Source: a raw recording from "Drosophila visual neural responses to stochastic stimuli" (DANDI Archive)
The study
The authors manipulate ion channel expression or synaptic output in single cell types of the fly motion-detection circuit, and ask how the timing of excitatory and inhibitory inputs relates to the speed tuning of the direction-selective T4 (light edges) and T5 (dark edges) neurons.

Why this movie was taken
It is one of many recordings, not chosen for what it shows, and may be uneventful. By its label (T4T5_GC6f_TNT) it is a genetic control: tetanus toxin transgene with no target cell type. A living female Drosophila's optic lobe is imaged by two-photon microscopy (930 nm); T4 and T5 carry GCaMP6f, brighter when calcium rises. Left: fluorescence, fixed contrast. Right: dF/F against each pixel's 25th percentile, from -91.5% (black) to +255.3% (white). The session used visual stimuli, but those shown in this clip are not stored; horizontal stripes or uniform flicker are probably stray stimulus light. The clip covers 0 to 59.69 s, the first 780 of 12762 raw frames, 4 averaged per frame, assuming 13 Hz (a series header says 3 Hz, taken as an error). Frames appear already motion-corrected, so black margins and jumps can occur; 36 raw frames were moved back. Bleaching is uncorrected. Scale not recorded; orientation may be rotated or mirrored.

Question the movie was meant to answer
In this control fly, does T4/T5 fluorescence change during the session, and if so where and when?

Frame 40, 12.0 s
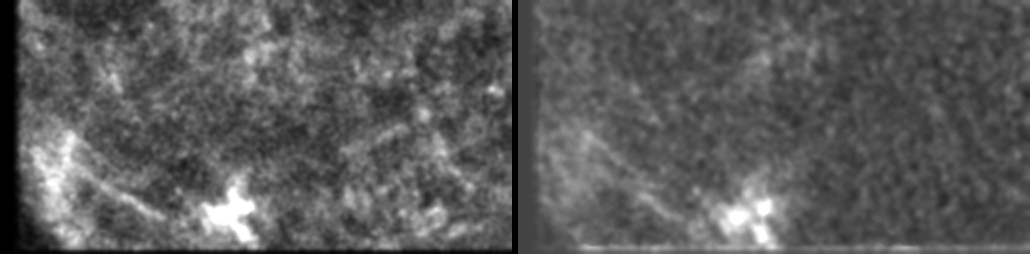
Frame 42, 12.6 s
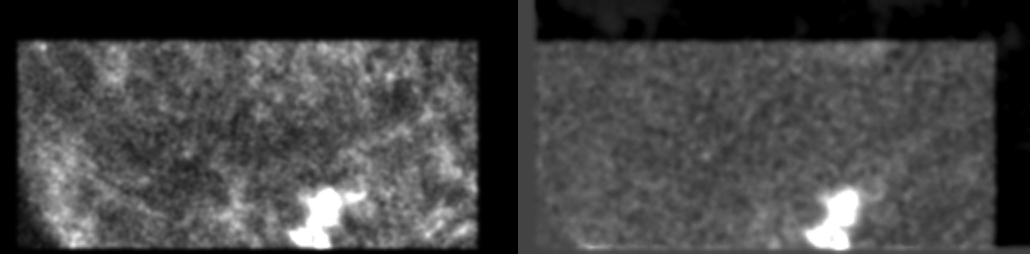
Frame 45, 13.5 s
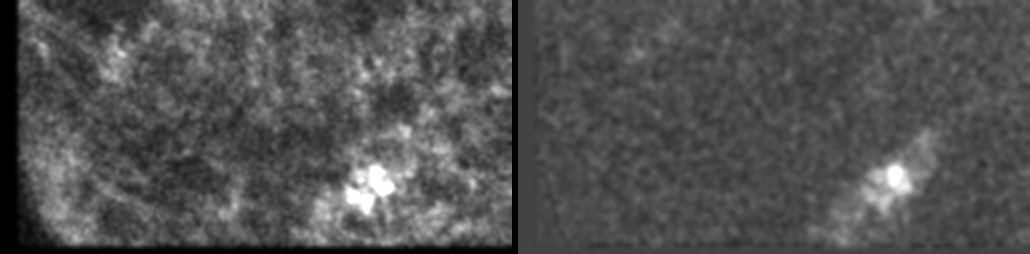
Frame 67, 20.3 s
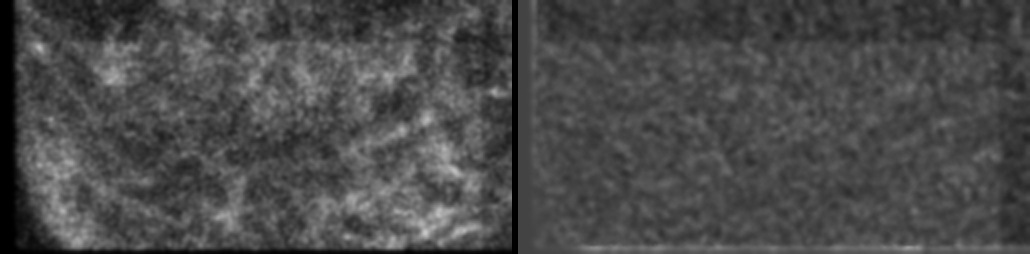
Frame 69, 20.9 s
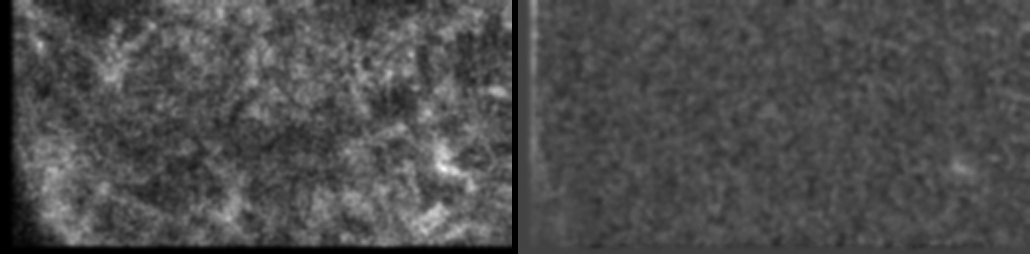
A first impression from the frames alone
Sweeps may pair as 1 with 3 and 2 with 4 by the processes recruited, although travel direction pairs them as 1 with 2 and 3 with 4. Frames: sweeps 1 (11.1-13.8 s) and 3 (33.5-35.4 s) both drive strong, partly saturating calcium in the right-hand oblique strip (13.5, 33.8 and 34.5 s lie close together there). Sweeps 2 (23.4-25.2 s) and 4 (46.2-48.3 s) barely drive that strip, and both drive clustered upper-left arbors and puncta (23.7 and 47.7 s). Direction reverses between sweeps 2 and 3. Established: T4 prefers light edges and T5 dark edges, and each has subtypes with opposite preferred directions. Inference: the order could be two edge polarities in one direction, then the same two in reverse, so the strip would hold mainly processes of one polarity with both directions represented. This goes beyond the reversal in the notes because it predicts which sweep shares polarity with which. With four sweeps and some depth movement, chance or unequal stimuli could give the same pattern.

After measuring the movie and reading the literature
Four sweeps: light, dark, light, dark edges
Leaked screen light indicates that the four waves of activity followed a bright edge, a dark edge, then both again in the opposite direction, as the first reader guessed, but the active strip is really two neighbouring bands, one per direction, as known for these neurons.

What cannot be tested comes first: there is no stimulus log, no second presentation in the clip, no T4-only or T5-only label, and the source paper could not be opened. Cell type and repeatability are therefore inferred or open.

The first reader guessed that the sweeps were two edge polarities in one direction, then the same two reversed. Leaked screen light offers a substitute for the log. In rec_15982887 the field brightens over frames 30-44, stays bright, darkens at 70-85, brightens at 110-124 and darkens at 150-164. In 6 of 6 movies the dim pixels follow that order, 24 of 24 steps. In three movies the step is equal in dim and bright pixels, as added light should be; in main it is slightly larger in bright pixels, and in two movies clearly larger, so calcium probably adds to it there. Sweeps 1 and 3 thus accompany light edges and 2 and 4 dark edges. Travel reverses after sweep 2 in main and two other flies; three gave no usable direction. The inferred order is supported.

In main the strip is driven more by light edges (0.57, 0.22, 0.41, 0.18), the upper-left arbors less so. But the pixels within the strip do not pair by polarity (r -0.03 and 0.14). They pair by direction (0.59 and 0.53), in two bands about 25-33 displayed pixels apart. This survives re-registration and averaging; without the moved-back frames the bands remain but r(1,2) falls to 0.17. So projection and motion handling could affect the strength of that pairing, not the band positions. Dark responses in the bands are weak, and over the whole field of main polarity and direction overlap are similar.

Across the other flies, direction overlap exceeds polarity overlap in 4 of 5; rec_15982306 is the opposite. The bands themselves were measured in one fly. They fit the known plan, where T4 and T5 cells of one preferred direction share a lobula-plate layer and opposite horizontal directions adjoin. Light-only tissue in main's lower left (335, 52, 233, 8 units) could be T4 axons or dendrites; untested.

Nearest opened paper: PMC8769539, which sorts T4/T5 terminals by ON and OFF edges and maps them to layers. Nothing biological is left as new except one strip's light bias, which rests on one presentation and may reflect a general light bias (10 of 12 pairs), imaging plane or stimulus strength.

Verdict: edge order supported; light-biased strip confirmed in one fly; 'same processes pair by polarity' not supported in the strip; biology already known.

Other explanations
1. Same polarity in all four bouts (the reader's refuter). For: nothing found. Against: background rises with 1 and 3 and falls with 2 and 4 in 6 of 6 movies. About 2%.
2. The slow step is tonic calcium or movement, not light. For: bright pixels step more than dim ones in rec_15982633 (25 against 15) and rec_15983097 (215 against 120), and a little in main (34 against 27). Against: equal steps in three movies, same timing in six flies, quiet-window alignment under 1 px in main. About 3% as the whole cause; likely a contribution in two movies.
3. Strip alternation is focus change or chance. For: single sweeps, shifts up to 5 px, moved-back frames in sweeps 1-3; z not measurable. Against: it alternates instead of drifting and survives removal of moved frames (241, 120, 209, 169 units, weaker). About 20%.
4. Weak dark response reflects stimulus strength or adaptation, not few T5 terminals. For: parameters unknown; light-biased in 10 of 12 pairs across flies, as a general light bias would give. Against: main's upper-left box responds as much or more to dark edges; rec_15983097 and rec_15982887 each reverse once. About 45% as a contribution.
5. One strip of T4 processes serves both directions (the reader's version). For: whole-strip averages; lower-left tissue in main and rec_15982306's blob behave so. Against: r(1,3) = -0.03 in the strip, bands about 25-33 displayed px apart under four analysis choices. About 8% for the strip.

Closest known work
Nearest: PMC8769539 (opened). GCaMP6f in T4/T5 terminals; ON and OFF edges in four directions used to extract terminals, mapped to lobula-plate layers. Same: polarity and direction identify terminals; front-to-back and back-to-front lie in different layers. Differs: repeats, 14 flies, known stimuli. Left as new here: only that stray light gives the edge order of these files, a technical point, and one strip's unreplicated light bias.
PMC13211874 (opened): T4/T5 recordings always started with ON and OFF edges in four directions; contrast and direction indices. Same: sequence type. Differs: subject is feedback neurons.
PMC10522332 (opened): T4- or T5-dominant ROIs by light versus dark edges. Differs: behaviour study; says filters prevented leakage, which is measurable here.
PMC5582866 (opened): T4 increments, T5 decrements; layer 1 front-to-back, layer 2 back-to-front, citing Maisak et al. 2013. Differs: local apparent motion.
PMC5047565 (opened): terminals activate direction-specific sublayers. Differs: gratings, no polarity.
Agrochao et al. 2020, tried as PMC7502748 (id from memory): not available.

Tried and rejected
- Whole-field map correlation: ambiguous in main; two quiet windows already correlate at 0.32 because of shared noise and structure, so small positive values are not evidence. In-strip correlation with a shift null was used instead.
- My earlier statement that the light step is equal in dim and bright pixels in five of six movies was wrong: three equal, main 21% larger, two clearly larger. Corrected. Its p values also treated frames as independent; step signs (24 of 24) replace them.
- Travel by peak time: no usable direction in rec_15982306, rec_15983097, rec_15982887.
- rec_15982306 pairs by polarity: blob 51, 4, 30, 3 units; arc seen only in sweep 2. Possibly dendrites or axons; unresolved and counted against.
- Subtracting quiet maxima at the light level keeps 10 of 12 pairs light-biased, but over-subtracts from dark sweeps, so the ratios in dim movies are inflated.
- A lower-right process bright in sweep 4 outlasts the sweep and was not used.

